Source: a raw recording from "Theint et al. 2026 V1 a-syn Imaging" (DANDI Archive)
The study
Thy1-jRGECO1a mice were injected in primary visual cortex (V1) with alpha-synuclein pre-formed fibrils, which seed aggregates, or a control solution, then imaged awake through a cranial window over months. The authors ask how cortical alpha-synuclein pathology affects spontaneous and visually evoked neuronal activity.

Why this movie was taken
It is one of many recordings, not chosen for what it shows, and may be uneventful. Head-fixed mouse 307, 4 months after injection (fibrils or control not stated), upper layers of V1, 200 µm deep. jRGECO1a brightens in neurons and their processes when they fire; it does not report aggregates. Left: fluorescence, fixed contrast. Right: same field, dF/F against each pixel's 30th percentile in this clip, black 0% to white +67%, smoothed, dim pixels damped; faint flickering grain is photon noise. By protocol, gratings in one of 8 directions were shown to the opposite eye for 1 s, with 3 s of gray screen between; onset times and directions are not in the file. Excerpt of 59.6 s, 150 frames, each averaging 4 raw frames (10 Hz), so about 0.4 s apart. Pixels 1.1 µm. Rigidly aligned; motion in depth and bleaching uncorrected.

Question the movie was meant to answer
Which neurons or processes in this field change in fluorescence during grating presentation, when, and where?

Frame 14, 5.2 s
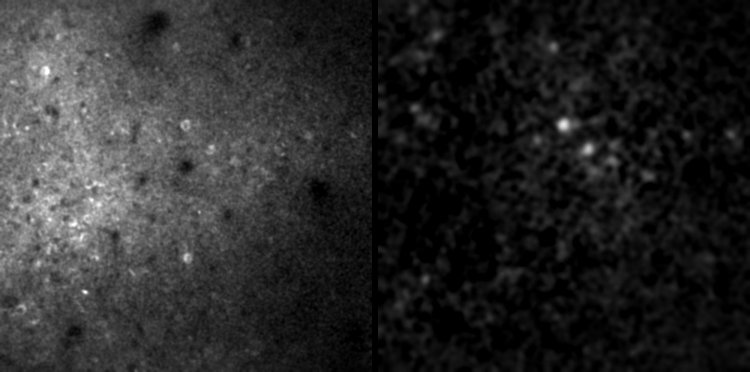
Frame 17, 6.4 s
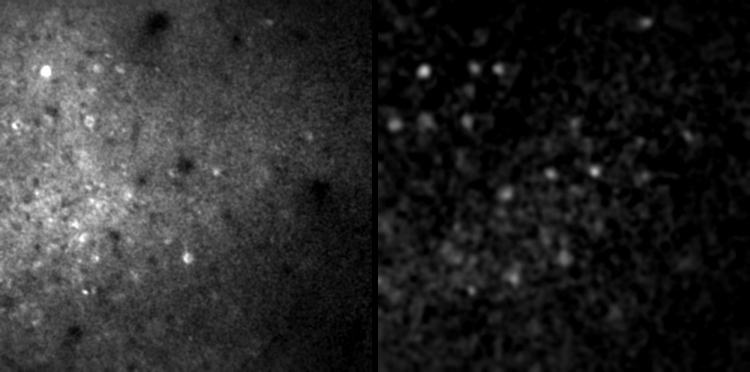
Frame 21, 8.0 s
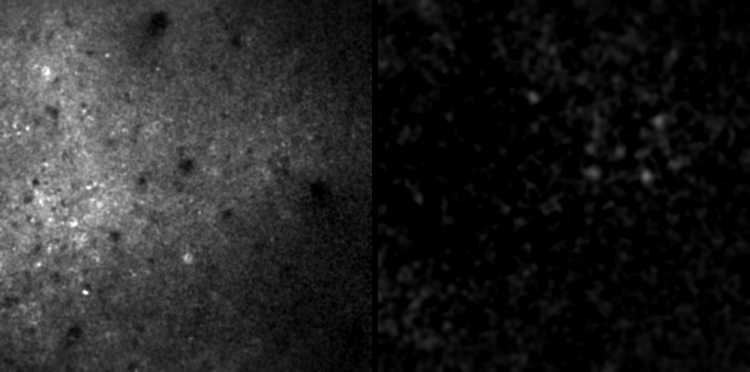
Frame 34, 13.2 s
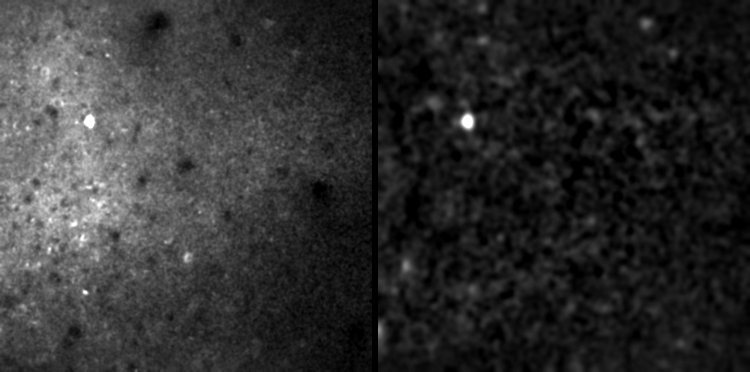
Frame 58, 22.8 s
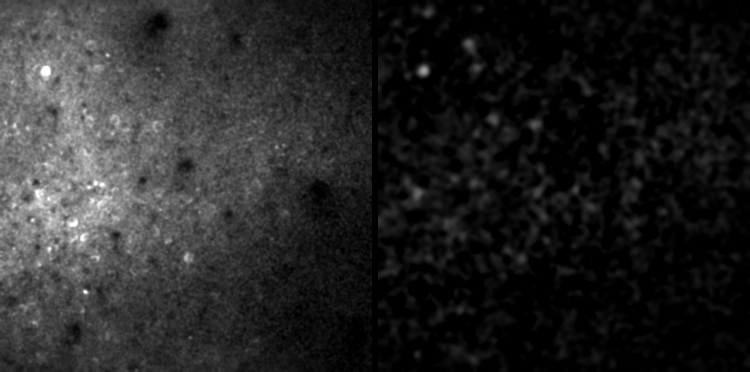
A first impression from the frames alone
Two of the brightest resting somata go dark together exactly as the shared response peaks. At 13.6 s the dF/F map has sharp soma-sized black holes at two resting-bright somata while neuropil rises everywhere; in the fluorescence image both look faint. The notes report only increases in that response. Elsewhere the two often vary together: both bright at 0.8, 6.4-6.8, 37.2-38.8, 42.8 and 54.4 s, both dim at 1.6-2.8, 40.8 and 56.0 s. Two explanations compete. Depth movement locked to the response could take both out of focus, making this pair a built-in focus monitor; the upper soma also alternates between a solid disc and a broader ring, as different optical sections through one cell would. Alternatively, tonically active cells are suppressed when the network is driven. A small constant punctum low in the bright region appears to stay visible at 13.6 s, which argues against a large uniform shift.

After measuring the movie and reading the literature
Two restless neurons coincidentally dim during one shared response
Two brightly flickering neurons in mouse visual cortex happened to be low during one of fifteen shared responses, which made them look like black holes on the processed map; they were not both low at the other responses, including the one most likely evoked by the same stimulus.

The test that would settle focus, depth against a z-stack, cannot be run, and grating directions are not recorded. Within those limits, the striking event is ordinary.

At 13.6 s two neurons about 257 µm apart look like black holes in a brightening field. After neuropil correction they are the only 2 of 100 somata in their lowest tenth, while 27 are in their highest. But they did not darken together. The upper cell was already dim and its raw brightness rises through the peak; only the lower dips, for one frame. Uncorrected, both sit near their 30th percentile.

Display processing produced the appearance: a 30th-percentile baseline clipped at zero paints low cells black, and strong haze reveals them. At four other joint lows the cells are as dim, but local background is 0-12 grey levels, against 52-54 here. Four-frame averaging also reduces the lower cell's dip to a single point. The minute-long excerpt offers only 15 responses.

The pair is jointly low at 1 of 15 response peaks, and a third of circular shifts give a peak as low. Other cells' response patterns recur best after eight cycles, as eight directions in fixed order would produce. At that probable repeat, frame 115, the pair is not jointly low: 0 of 1. Suppression is thus not general, and one direction-specific repeat failed; one is too few to exclude it.

Focus is unlikely but not excluded. Puncta contrast at this frame is normal as a group, whereas blur matching the lower cell's loss would destroy it. Fine structure around each soma also keeps its contrast. Against this, puncta contrast anticorrelates with the lower cell (r = -0.34, outside its shift null), opposite to blur but compatible with some z-motions. It also falls with haze, and the difference between dim and bright frames vanishes in the ten most stable puncta.

What is seen: two cells co-vary at r = 0.48, 0.50 without the cycle, and a third joins. About 1.4% of pairs do as well. Both are weakly phase-locked to the cycle. The cause, whether arousal, running or shared input, is untested, and nothing here extends beyond three somata in one clip.

The nearest paper opened reports V1 neuropil responses more reliable than neighbouring somata (PMC5519560). This indicator's half-decay, 110-180 ms (PMC6181368), permits such dips. Other movies show single spots, hard to separate from noise. The source paper could not be opened.

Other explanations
A. Depth movement (about 10%). The decisive test, frame-by-frame depth against a z-stack, cannot be run: no stack. Against my reading: mean contrast of 20 puncta anticorrelates with the lower soma (r = -0.34; shift null -0.20 to 0.26), and is higher in 8 joint-dim than 22 joint-bright frames (1.03 vs 0.98, SE 0.017). That is opposite to blur but could be z-motion favouring another plane. Contrast also falls with haze (r = -0.32), and the dim-bright difference vanishes in the 10 most stable puncta (0.978 vs 0.978). Against movement: puncta at frame 35 are unremarkable as a group (0.98, SD 0.047), though individually scattered (8 of 20 above 1); blur mimicking the lower soma's loss would cut them to 0.13-0.23 (blur only approximates defocus). Fine structure within 14-45 px of each soma keeps its contrast (gain 1.07 and 1.11; blur control 0.54 and 0.53; the lower gain is noisy, SD 0.22). The lower soma's normalised radial profile changes little (1.40/1.48/1.20 bright, 1.31/1.54/1.26 dim, 1.29/1.66/1.33 frame 35). Lateral shift is 0.1 px or less. Pair r survives regressing out puncta, gain, shift and haze (0.455).
B. Suppression when the network is driven (about 5%, one-direction form only). General form rejected: 1 of 15 peaks. Direction logs are absent, but response patterns of the 98 other somata resemble each other most at a lag of 8 cycles (0.21-0.32; all other lags 0.06 or less), as a fixed order of 8 directions predicts; the best match to frame 35 is frame 115, where the pair is not jointly low: 0 of 1 repeats. For: upper soma lowish there (0.23), and its late peak (0.8-1.2 s); its notch at the peak appears only with neuropil subtraction. One repeat is too few to exclude it.
C. Noise, saturation, bleaching or splicing alone (about 3%). Dip is several times patch noise; saturation affects bright frames; thirds of the clip average 232.9, 228.5, 228.7.

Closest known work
Nearest: PMC5519560 (opened in passages): V1 layer 2/3, gratings; neuropil responses are more reliable than neighbouring somata and coherent over 200 µm. Same: shared neuropil rise while individual cells do otherwise. Differs: OGB/GCaMP6s, population statistics. Left as new: only this particular trio of co-varying somata in one clip, no new principle.
PMC6181368 (opened in passages): Thy1-jRGECO1a half-decay 110-180 ms, lysosomal accumulation.
PMC7318612 (opened in passages): axial motion of microns brightens some V1 boutons and dims others; larger structures change less. The focus rival, in boutons.
PMC5289925 (opened in passages): V1 activity correlates with locomotion (-0.30 to 0.81); untested here.
PMC8643497 (opened in passages): fibril-seeded mice, S1, raised whisking-related correlations; treatment unknown here, so no inference.
Other search results (15, 16, 22, 23, 27, 28) read only as title and opening.

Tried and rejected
Neuropil coefficients 0 to 1: frame-35 rank runs from 30th to 8th lowest (lower) and 46th to 1st (upper), so the extremity depends partly on subtraction. Correlation of either soma with haze: 0.04, -0.08. Similarity to the frame-35 response pattern does not predict joint dimness (r -0.03 to -0.15). My first report said that none of the other joint-low frames differs except in haze and that the cells vanish there; narrowed, because frames 9 and 121 have some haze and a faint hole. First ensemble script failed on a coding error and was rerun. Depth against a z-stack: impossible. Cross-session matching: abandoned, fields differ.

